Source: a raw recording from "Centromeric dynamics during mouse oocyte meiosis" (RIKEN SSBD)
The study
Confocal time-lapses of mouse oocytes in meiosis, on SUMO, PIAS ligases (SUMO E3 ligases), Sgo2 and PP2A at centromeres, and on centromeric cohesion. Rec8 is the meiotic cohesin subunit that separase cuts.

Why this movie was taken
It is one of several recordings, apparently for Fig. 4A-C, of oocytes expressing dominant-negative PIAS tethered to kinetochores through CENP-C and a Rec8 fragment, either cleavable or non-cleavable by name. This one has the non-cleavable version, mNeonGreen-PIAS(dn)-Rec8f(nc)-CENP-C. Left: fluorescence, maximum projection of 10 planes 2.6 µm apart; green is mNeonGreen on the fusion, magenta is H2B-mCherry (chromosomes). Right: transmitted light, middle plane. Field 30 µm, 0.119 µm per pixel. 161 frames about 5.86 min apart, 0 to 937.1 min; stage at the first frame not recorded. Eight frames are missing and black. Jumps of the whole field are probably re-centring. Images are smoothed, gamma 0.8, fixed contrast per channel, bleaching uncorrected; weak green may be mostly background. Projection hides depth, and events between frames are missed.

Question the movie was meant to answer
Where and when is the non-cleavable fusion seen relative to the chromosomes, and how do the chromosomes behave over the recording?

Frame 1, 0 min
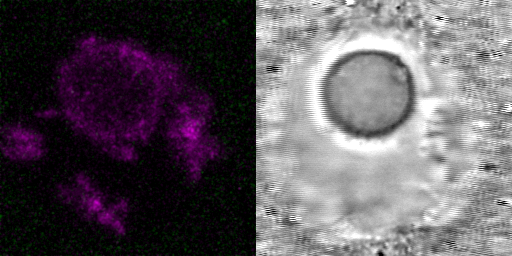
This mouse oocyte is still in prophase arrest, with an intact nucleus (germinal vesicle) roughly 20–25 µm across. Transmitted light shows a smooth nucleoplasm cleared of the granular cytoplasm and one large round nucleolus about 10 µm wide. H2B-mCherry marks chromatin forming a shell around that nucleolus, plus separate clumps farther out, probably near the nuclear envelope. The chromatin is diffuse, with no individual bivalents resolved. A chromatin rim around the nucleolus is typical of fully grown oocytes nearing competence to resume meiosis.

In normal meiosis I, Cdk1 activation dissolves the envelope, bivalents condense, and a spindle aligns them. Separase then cuts Rec8 along the arms, releasing homologues, while Sgo2–PP2A keeps centromeric Rec8 uncut so that sister chromatids stay together until meiosis II.

Here CENP-C should carry dominant-negative PIAS to kinetochores, presumably to disturb local SUMO ligation. By design, separase should not sever the Rec8 linker, so PIAS(dn) should stay tethered through anaphase I; the cleavable version would be released. The fusion's own Rec8 fragment need not act as cohesin.

No mNeonGreen foci stand out on the chromatin. The weak diffuse signal is not uniform: it is about five times lower over the nucleus than over the cytoplasm. Part may be autofluorescence, but it suggests that what fusion exists is kept out of the nucleus, away from centromeres.

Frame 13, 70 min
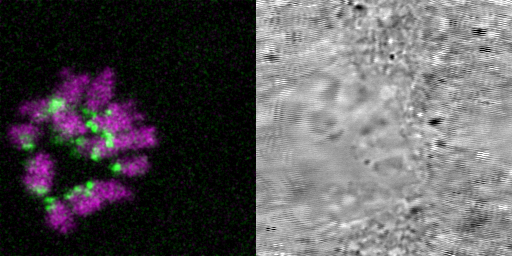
The oocyte has resumed meiosis: its nucleolus disassembled, its envelope broke down and its chromatin condensed into separate chromosome bodies, probably bivalents. The round nucleolus persisted at 41 min, with chromatin drawn up along the nuclear margin. By 47 min only a small dark remnant was in view, and H2B-marked chromatin lined a still clear nuclear space. The margin of that space blurred by 59 min, as expected from rising Cdk1 activity.

The fusion appeared at chromosomes in the same step. No foci stood out at 47 min, but weak mNeonGreen spots were present at 53 min, and they brightened through 59 and 70 min. Until 41 min the diffuse signal was several-fold lower in the nucleus than in the cytoplasm; that exclusion weakened at 47 min and had nearly gone at 53 min, just as the foci formed. This timing favours access over gradual translation: the fusion was probably cytoplasmic and dilute, and bound kinetochores once the envelope opened. Regulated CENP-C binding is also possible. Many foci sit at chromosome ends, fitting telocentric mouse centromeres.

The chromosomes have since drawn together, most foci facing inward and arms outward. Probably kinetochores are engaging a central microtubule mass, unlabelled here, in early prometaphase I.

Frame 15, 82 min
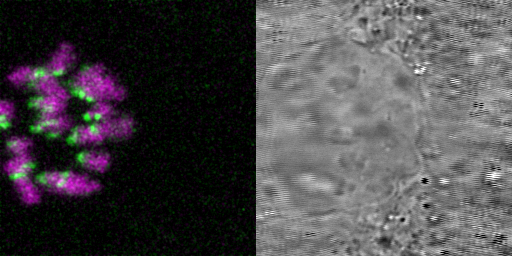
The oocyte is in early prometaphase I, and its condensed bivalents are spreading into a looser ring around a chromatin-poor centre. The inward-facing arrangement seen at 70 min persists, with most CENP-C-tethered fusion foci toward the interior and H2B-marked arms pointing outward. Chromosome bodies have separated, making paired or short, elongated foci easier to see. In wild-type mouse oocytes, chromosomes form a similar prometaphase belt around a growing microtubule mass, so a spindle is probably enlarging inside this ring. Pairs may be sister or homologous kinetochores; projection cannot distinguish them. No metaphase plate has formed.

The group also moved about 3 µm away from the nearest edge of the clear zone, which did not move with it, so whole-field drift alone does not explain the shift. Spindle or actin forces, or slight rotation, could.

A sharp margin still surrounds an organelle-poor region about 20 µm across, although the envelope no longer keeps the fusion out. Membrane remnants or excluded organelles could form it.

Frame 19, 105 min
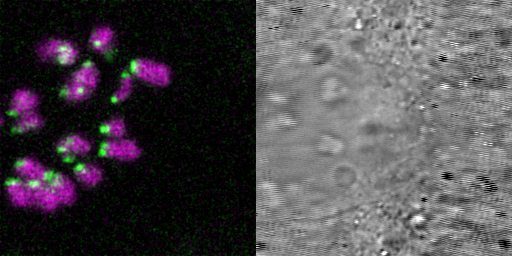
The oocyte is still in prometaphase I, and its bivalents have opened into a wider ring about 20 µm across, cut off at one side of the field. Most of the opening came between 88 and 100 min: chromosomes crowding the middle at 88 min had moved apart by 100 min, leaving compact, separate bodies. Most CENP-C-tethered foci still face inward with arms outward, so a growing microtubule mass is probably pushing the ring open, though neither microtubules nor motors are labelled.

Several bodies carry two foci at the same inner end, as expected if the homologous kinetochores have not yet turned to opposite poles. One slender bivalent differs, with foci at opposite ends about 3 µm apart, suggesting opposed pulling; projection angle could contribute. No plate has formed.

The margin of the clear zone was crisp at 88 min but is now blurred and granular on one side. Envelope remnants are probably dispersing and organelles moving in, although focus may contribute.

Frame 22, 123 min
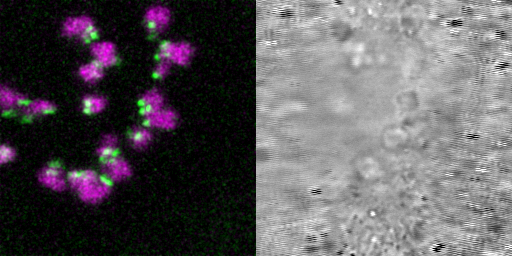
The oocyte is still in prometaphase I, and its bivalents are being redistributed along the ring rather than lining up on a plate. The crowded group at the lower edge loosened by 117 min into separate bodies strung along an open arc, with a chromatin-poor centre. Most CENP-C-tethered fusion foci along the arc still face inward, consistent with kinetochores held on the surface of an unlabelled microtubule mass.

Orientation remains unsettled. One bivalent, or two overlapping, inside the arc changes its focus arrangement in nearly every frame, probably by rotating. The slender bivalent keeps foci at opposite ends, but their spacing rises to nearly 4 µm at 117 min and falls to about 2 µm at 123 min. Tilt or transient pulling could explain this; it does not show stable bi-orientation.

The chromosomes also moved 4–5 µm into the former margin of the clear zone, now hard to trace, while nearby granules shifted less. The nuclear remnant is therefore probably ceasing to confine them, though focus may contribute.

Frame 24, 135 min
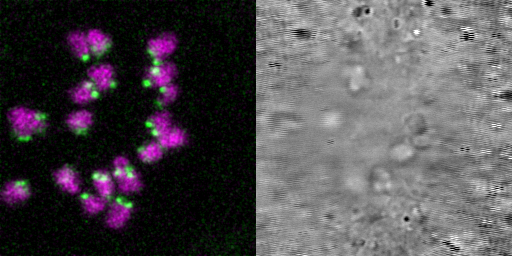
The oocyte remains in prometaphase I. Its bivalents are loosening and rotating individually, still with no plate or common axis. At the lower end of the arrangement, a crowded mass of chromosomes resolves into separate bodies by 135 min, each with its own CENP-C-tethered foci.

At one side, a cluster stretched over about 6 µm shortens into a compact body with foci on two faces, through rotation, recoil or overlap of two bivalents. A lone bivalent swaps a sharp pair of foci for one diffuse patch on a different face, so it has probably turned or tilted; loss of fusion is less likely because neighbouring foci stay bright.

Most bivalents shift together by about 2 µm, possibly through drift, but one near the field edge moves about 4.5 µm, so it also moves relative to them. Such independent motion suggests unstable, shifting kinetochore–microtubule attachments. The bodies inside the outline may lie above or below its centre, making the "ring" partly a projected shell.

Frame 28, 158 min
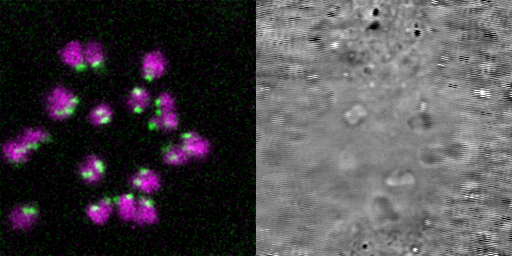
The oocyte is still in prometaphase I, and its bivalents are dispersing over what is probably a growing microtubule mass, with no plate or common axis. The lower bivalents crowded together again by 141 min and stayed packed at 146 min. Most of the release came between 146 and 152 min, when two moved inward and the rest spread along the edge. By 158 min one inner body carries two pairs of CENP-C-tethered foci, either two bivalents overlapping in projection or one with its sister kinetochores partly resolved.

A few bivalents inside the outline now show foci on opposite sides about 2 µm apart, while most peripheral ones still face inward. Opposed pulling may be beginning, but rotation fits equally well. The side cluster that shortened by 135 min is long again, with foci along its middle, favouring two shifting bivalents over recoil of one.

The fusion stays focal throughout. Roughly 100 min after envelope breakdown, lack of a plate is also normal in wild-type mouse oocytes, so it shows no PIAS(dn) defect.

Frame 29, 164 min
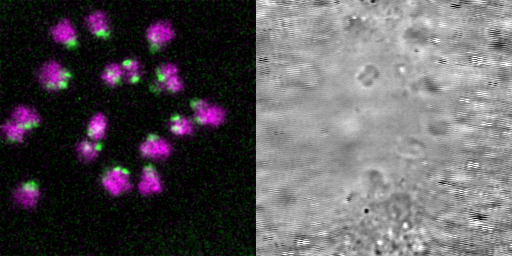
The oocyte remains in prometaphase I, and its bivalents keep rearranging individually without forming a plate. The inner body with two pairs of CENP-C-tethered foci has become two bodies about 3 µm apart, each carrying fusion signal. This favours the earlier reading of two bivalents overlapping in projection, although one bivalent losing its arm connection early cannot be ruled out.

Neighbours at the top and right edges spread apart by about 1–1.5 µm, while two inner bodies draw together from nearly 5 to about 2 µm. Two lower bivalents probably now overlap. Most edge foci still face inward, and one lower bivalent tapers toward its foci, suggesting a pull at its kinetochores. One inner bivalent keeps opposed foci about 2 µm apart with only a slight turn, so opposed attachment is plausible there, but two time points do not establish it.

The common shift of roughly 3–4 µm is shared by cytoplasmic granules, so it is mostly drift or re-centring, not chromosome transport.

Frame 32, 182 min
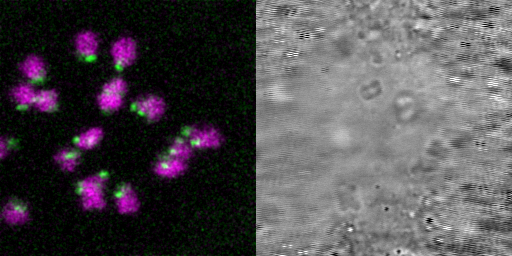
The oocyte is still in prometaphase I, with no plate or common axis, and its bivalents are jostling into new neighbourhoods. The two inner bivalents touch end to end at 170 min, swing around each other and by 182 min overlap as one compact mass, so they were probably passing rather than linked. The opposed CENP-C-tethered foci I thought might be bi-oriented were already rearranged at 170 min, which argues against stable opposed attachment there.

A bivalent group on one side resolves into two bodies while three on the other close into a chain, as expected if kinetochores keep sliding, releasing and recapturing unlabelled microtubules. Most outer foci still face inward. Lower foci spread from about 1 to 3 µm apart, but two overlapping bivalents could explain this.

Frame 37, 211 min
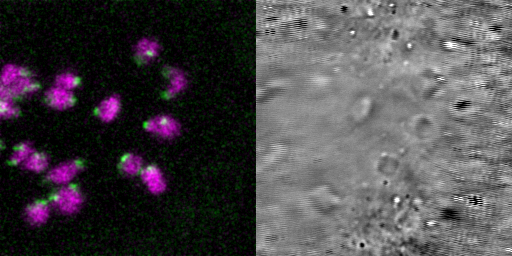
The oocyte is still in prometaphase I, and its bivalents keep exchanging neighbours with no plate or common axis. Two inner masses at 182 min give way to three or four bodies by 187 min, supporting passing bivalents rather than linked ones. The three-bivalent chain packs together, then separates between 199 and 211 min, while another crowd gathers at the opposite edge.

Some kinetochores appear to be under tension. One outer bivalent bows outward into a crescent at 199 and 211 min, with CENP-C-tethered foci at both tips nearly 3 µm apart, and a bivalent freed from the chain tapers to a focus. Pulling from the interior on both kinetochores would fit the crescent, but so would a tilted view. Attachment elsewhere still looks unstable: a central bivalent's brightest focus is on opposite sides at 205 and 211 min, probably through rotation.

The fusion remains focal. At about 2.5 h after envelope breakdown, unsettled orientation is also normal in wild-type oocytes.

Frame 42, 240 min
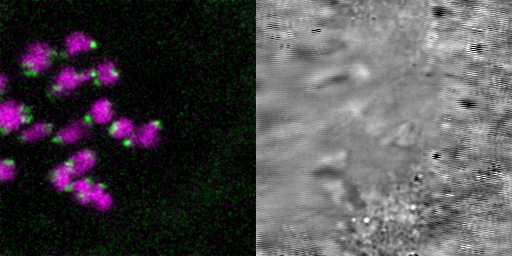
The oocyte is still in prometaphase I, but some bivalents now appear to be orienting along a shared axis, which would fit an unlabelled microtubule mass becoming bipolar. The ring's empty centre fills, mainly between 217 and 228 min, and outlying bivalents join the group by 240 min. The granular cytoplasm beside them shifts much less, so the inward movement is not only drift.

One outer bivalent carries CENP-C-tethered foci at opposite ends, about 4 µm apart and at nearly the same tilt, from 228 to 240 min. This is the most persistent sign of opposed pulling so far. Two or three elongated bodies lie roughly parallel to it, although the upper stretched one may be two overlapping bivalents. A lower bivalent still points both foci inward at 234 min before joining a chain, so orientation is uneven.

No clear plate has formed. About 3 h after envelope breakdown, partial bi-orientation is also expected in wild-type oocytes, so PIAS(dn) shows no evident effect.

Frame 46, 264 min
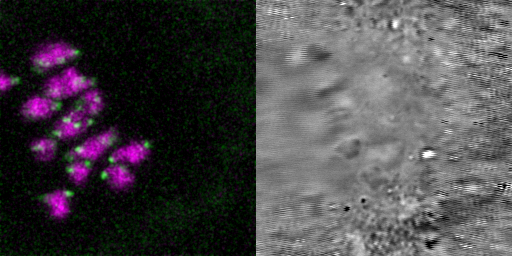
The oocyte's bivalents are beginning to congress: many now lie side by side in a loose oblique band, their long axes roughly parallel and crossing it. This strengthens the 240 min reading that the unlabelled microtubule mass is becoming bipolar, with poles probably on either side of the band. The lower chain broke up by 252 min, and most side-by-side order appeared between 258 and 264 min. Over that last step one outlying bivalent apparently moved about 4 µm toward the band while neighbours shifted only about 1 µm, suggesting active transport.

The outer bivalent noted earlier still has CENP-C-tethered foci at opposite ends, about 4.5 µm apart, so its orientation has lasted some 36 min and probably reflects stable opposed pulling. The lowest bivalent instead keeps two foci about 3 µm apart on its inner side from 252 min, consistent with lateral or same-pole attachment. The plate is incomplete, as can be normal about 3.5 h after envelope breakdown.

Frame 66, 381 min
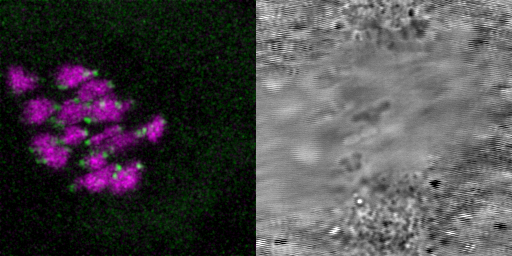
The oocyte has built a bipolar spindle, and most of its bivalents are bi-oriented around the equator without settling into a tight plate. Fine striations cross the organelle-poor zone in transmitted light from about 322 min, parallel to the bivalents' long axes. They are probably spindle fibres, which supports the bipolar reading at 264 min.

Many bivalents now carry CENP-C-tethered foci at ends facing opposite spindle sides. The clearest is a thin rod with end foci about 5 µm apart from 305 to 363 min, lying to one side of the main band. If it is one bivalent, its kinetochores are pulled in opposite directions while arm cohesion still holds the homologues, so bi-orientation came without centring. By 381 min it cannot be identified with confidence, and the band is looser and broader along the spindle, through oscillation or tilt, not segregation.

The fusion stays focal but is declining: relative to H2B, chromosomes now carry about a third of the fusion signal they had at 82 min, while cytoplasmic mNeonGreen has roughly tripled and H2B is steady. Gradual release, local turnover or bleaching could cause this; anaphase separase activity cannot, because homologues are still joined. About 5.5 h after envelope breakdown, incomplete alignment might reflect PIAS(dn), but needs a control.

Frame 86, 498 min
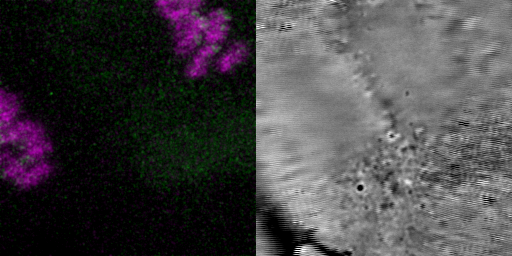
The oocyte has completed alignment and entered anaphase I. Stragglers lay beside the band from 398 to 439 min; by 480 min they had joined a more compact plate crossed by spindle striations, so the incomplete alignment at 381 min did not persist. The plate was still single at 486 min; at 492 min two chromosome sets lay about 10 µm apart, and by 498 min at least 24 µm, with no laggards or bridges visible between them. Such rapid separation implies APC/C-driven separase activation and cutting of endogenous arm Rec8, with spindle elongation probably adding distance.

In transmitted light, a granular line lies midway between the masses, nearly perpendicular to their axis, probably the spindle midzone or an ingressing furrow.

At 492 min many fusion foci lie toward the poleward ends, as expected if kinetochores lead. Relative to H2B, fusion signal stays near its late-metaphase level through 492 and 498 min, so no abrupt loss accompanies separation. That fits an uncleaved tether but is not diagnostic: two of three recordings with the cleavable version also show no clear step, and the third drops only at the first anaphase frame and partly recovers. PIAS(dn) did not block homologue separation; sister cohesion cannot be resolved. Anaphase about 7 h after envelope breakdown is not obviously delayed.

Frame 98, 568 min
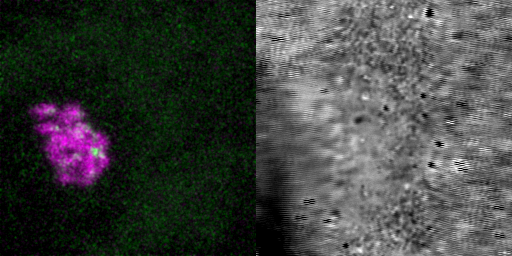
The oocyte has passed from anaphase I into the transition toward meiosis II. Only one chromosome set remains in view, with about half the metaphase H2B signal; it stays condensed rather than forming an interphase nucleus, as expected between the meiotic divisions. At 504 min it lies on the granular-cytoplasm side of the line between the two sets, so it is probably the oocyte-retained one. From 515 to 556 min it is a compact mass about 8–10 µm across, with many CENP-C-tethered foci on its side facing the granular cytoplasm, probably the poleward side.

By 568 min the mass has loosened: several bodies project from one end and the foci no longer form a clear edge row. Microtubules reorganising into a meiosis II spindle could cause this, though rotation contributes in projection.

The fusion does more than persist. Its signal relative to H2B rises about 2.5-fold, from near 0.10 at 504 min to 0.26 at 551 min, so kinetochores probably gain fusion from the cytoplasm as the oocyte exits meiosis I, although focus could contribute. It is already falling at 568 min. The same rise follows anaphase with the cleavable version, so foci after separation do not show that the tether here stayed uncut. Sister cohesion remains unresolved.

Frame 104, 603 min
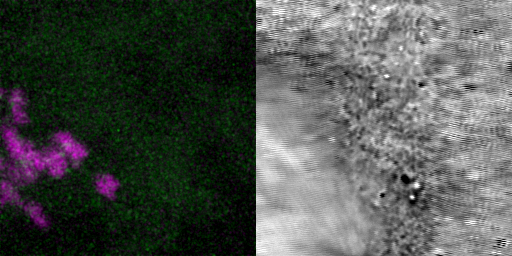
The oocyte has probably entered prometaphase II: its compact chromosome set opens into separate bodies, likely sister-chromatid pairs, on a forming spindle. The set loosens through 580 min, stretches to about 17 µm by 586 min, then breaks into scattered groups by 592 min. One body stays detached, about 4–5 µm from its nearest neighbour by 603 min. A smooth, organelle-poor zone becomes well defined beside the granular cytoplasm as this happens, and pale oblique streaks cross it at 603 min, probably spindle fibres. This supports the set being the oocyte-retained one.

Shifting attachments could scatter intact dyads, as in normal prometaphase II. Recordings with the cleavable version scatter at the same stage, so the scatter itself is no sign of a non-cleavable effect. Premature loss of centromeric cohesion would also scatter chromosomes; the bodies are too poorly resolved, and cut off by the field edge, to tell.

Kinetochores lose much of the fusion as the set opens. Relative to H2B, fusion signal falls from 0.17 at 568 min to about 0.10 by 580 min while total H2B is unchanged, so depth or general bleaching does not explain it. The cleavable version falls in the same way, which points to release tied to this stage rather than to separase. After 586 min only faint patches remain.

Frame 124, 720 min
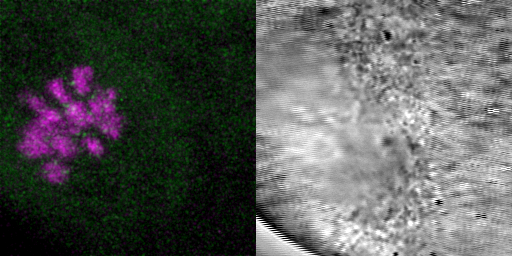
The oocyte has gathered most of its chromosomes onto a plate, probably approaching metaphase II. The groups scattered at 603 min form an oblique band by 621 min, and by 644 min a compact one about 16 µm long and 5 µm wide, so most of the scatter was reversible, as when dyads congress.

A few small bodies escape the plate. One sits just off it at 638 min, two lie beyond opposite faces at 650 min, and single ones are seen 2 µm or so away at 656 and 668 min and on the other side at 674 min. Each holds only about 1–2% of the chromosomal H2B signal; an average dyad should hold 5%, and the smallest a little over 2%. They could be single chromatids, which cannot attach stably to both poles, so limited loss of centromeric cohesion is plausible. The smallest dyad, or one partly outside the imaged depth, could look similar.

By 703 min the band is broader, and by 720 min it is a rosette about 12 by 14 µm with bodies projecting outward. The spindle may have tilted until its plate is seen nearly face-on; loosening alignment could look similar. No two sets separate, so anaphase II is not evident.

Faint CENP-C-tethered foci persist, some at the rosette's interior. The cell surface now in view lies about 8 µm from the nearest chromosome, consistent with a spindle near the cortex.

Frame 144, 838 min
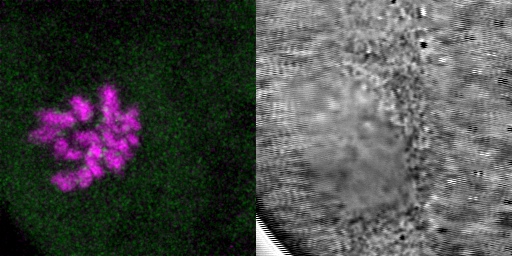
The oocyte holds its chromosomes in meiosis II without anaphase II, but they keep rearranging instead of returning to a compact plate. The rosette opens into well-separated bodies at 738 min and closes into a denser mass by 779 min. At 744 and 750 min one small body, with under 2% of the H2B signal, lies just off the group, again closer to a chromatid than to an average dyad. At 820 min the chromosomes form two groups with a gap of about 2 µm, then rejoin by 832–838 min in a loose, partly radial array about 13 µm across, so the gap was not segregation.

Oblique streaks, probably spindle fibres, cross the organelle-poor zone at 797 min. That weakens my face-on reading at 720 min, since a spindle lying near the image plane should show its plate as a band, although a tilted spindle fits both.

Wild-type oocytes usually hold a tight metaphase II plate by about 5.5 h after anaphase I. Persistent PIAS(dn) might destabilise attachment or cohesion, but imaging stress could too. A few chromatids can also come apart without it: in one study 8% of eggs from young control mice showed premature sister separation (PMC5454377).

Faint CENP-C-tethered foci remain, several at inner chromosome ends. H2B-mCherry is brighter than at 720 min, so depth or continued reporter loading affects its brightness.

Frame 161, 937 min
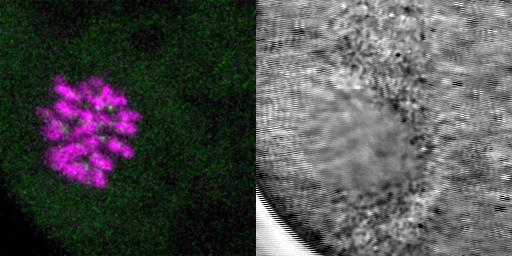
The oocyte ends the recording still in meiosis II: its chromosomes change spacing within one group, with no anaphase II. From 855 to 873 min they spread into separate bodies, one at the upper margin clearly smaller and dimmer than the rest. By 890 min it has rejoined a more even group of roughly 20 resolvable bodies, which packs more densely by 937 min. Mouse oocytes should have 20 dyads at this stage, so the count argues against wholesale separation into about 40 chromatids, although overlap could hide some singles and the small body may be one.

The group stays about 12–14 µm across, with many arms outward at 855–890 min, so a plate seen obliquely or face-on remains plausible. My 838 min suggestion of destabilisation is therefore less secure. Streaks in the organelle-poor zone could be fibres or chromosome outlines.

Faint CENP-C-tethered foci persist between chromosomes and at inner ends, over 7 h after homologue separation. Faint foci also remain this late with the cleavable version, so they do not show that the tether is uncut. Absence of anaphase II is expected in unfertilised oocytes and shows no PIAS(dn) block.

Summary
The mouse oocyte leaves prophase arrest, separates homologues and rebuilds a chromosome array in meiosis II. The nucleolus and envelope disassemble between about 41 and 59 min, and chromatin condenses into bivalents. The CENP-C-tethered fusion appears on them in the same step. The bivalents form a ring, probably around a growing microtubule mass, and shuffle as attachments presumably form and fail. From about 228 min some bi-orient; a band forms by 264 min, and probable spindle fibres are seen from 322 min. Opposed pulling resisted by arm cohesion would explain bivalents stretched between end foci.

Stragglers join a more compact plate by 480 min. Homologues separate between 486 and 498 min, which implies separase activity. The set remaining in view, probably the oocyte's, stays condensed, scatters at 586–603 min and mostly regathers by 644 min, but a few small bodies lie off the plate at 638–674 and 744–750 min. It then loosens and rearranges as one group until 937 min, without anaphase II. A tilted plate could explain part of that looseness.

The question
Largely answered for location and timing. The fusion is undetected on chromosomes at 0–47 min, then focal from 53 min, mostly at chromosome ends, facing the ring's interior (135, 211 min) and later opposite spindle sides (264–381 min). Relative to H2B it peaks at 82 min and falls about five-fold before anaphase, shows no step at separation, rises again to 551 min, drops by 580 min, and leaves faint foci in meiosis II (937 min). Chromosomes bi-orient, align, separate between 486 and 498 min, and regroup without anaphase II.

The non-cleavable design leaves no distinctive mark in the signal: three recordings of the cleavable version show the same early decline, a rise after anaphase (weak in one) and scattering, and faint late foci. Persistence therefore does not show that the tether stayed uncut. Sister cohesion is unresolved here. Chromatid-sized bodies hint at limited loss, but without uninjected controls no PIAS(dn) effect can be assigned.

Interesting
1. Fusion foci appear at 53 min, as diffuse mNeonGreen stops being excluded from the nucleus. The envelope probably kept the fusion from centromeres; regulated CENP-C binding could add to this. Timing is confident; mechanism is moderate, as some diffuse signal may be autofluorescence. Add a nuclear localisation signal, or hold oocytes in prophase and look for foci.

2. A thin rod, probably one bivalent, keeps foci about 5 µm apart at opposite ends beside the main band (305–363 min). Bi-orientation may precede centring, or PIAS(dn) may impair congression. Confidence is low to moderate, since overlap is possible. Track kinetochore pairs in 3D with labelled microtubules, against controls.

3. Kinetochore fusion falls before anaphase while cytoplasmic signal rises about four-fold, then rebounds after anaphase with either linker. Binding of the CENP-C part may change with the cell cycle, and new fusion could refill kinetochores. Confidence is moderate that this is not cleavage. Photobleach foci before and after anaphase, block translation, and immunoblot for fragments.

4. Small bodies off the meiosis II plate hold about 1–2% of the H2B signal. They may be single chromatids. A second non-cleavable recording shows many small scattered bodies; a third and the three cleavable ones show no such isolated small bodies at the plate stage. Confidence is low to moderate, with six oocytes. Count kinetochores per body in chromosome spreads.

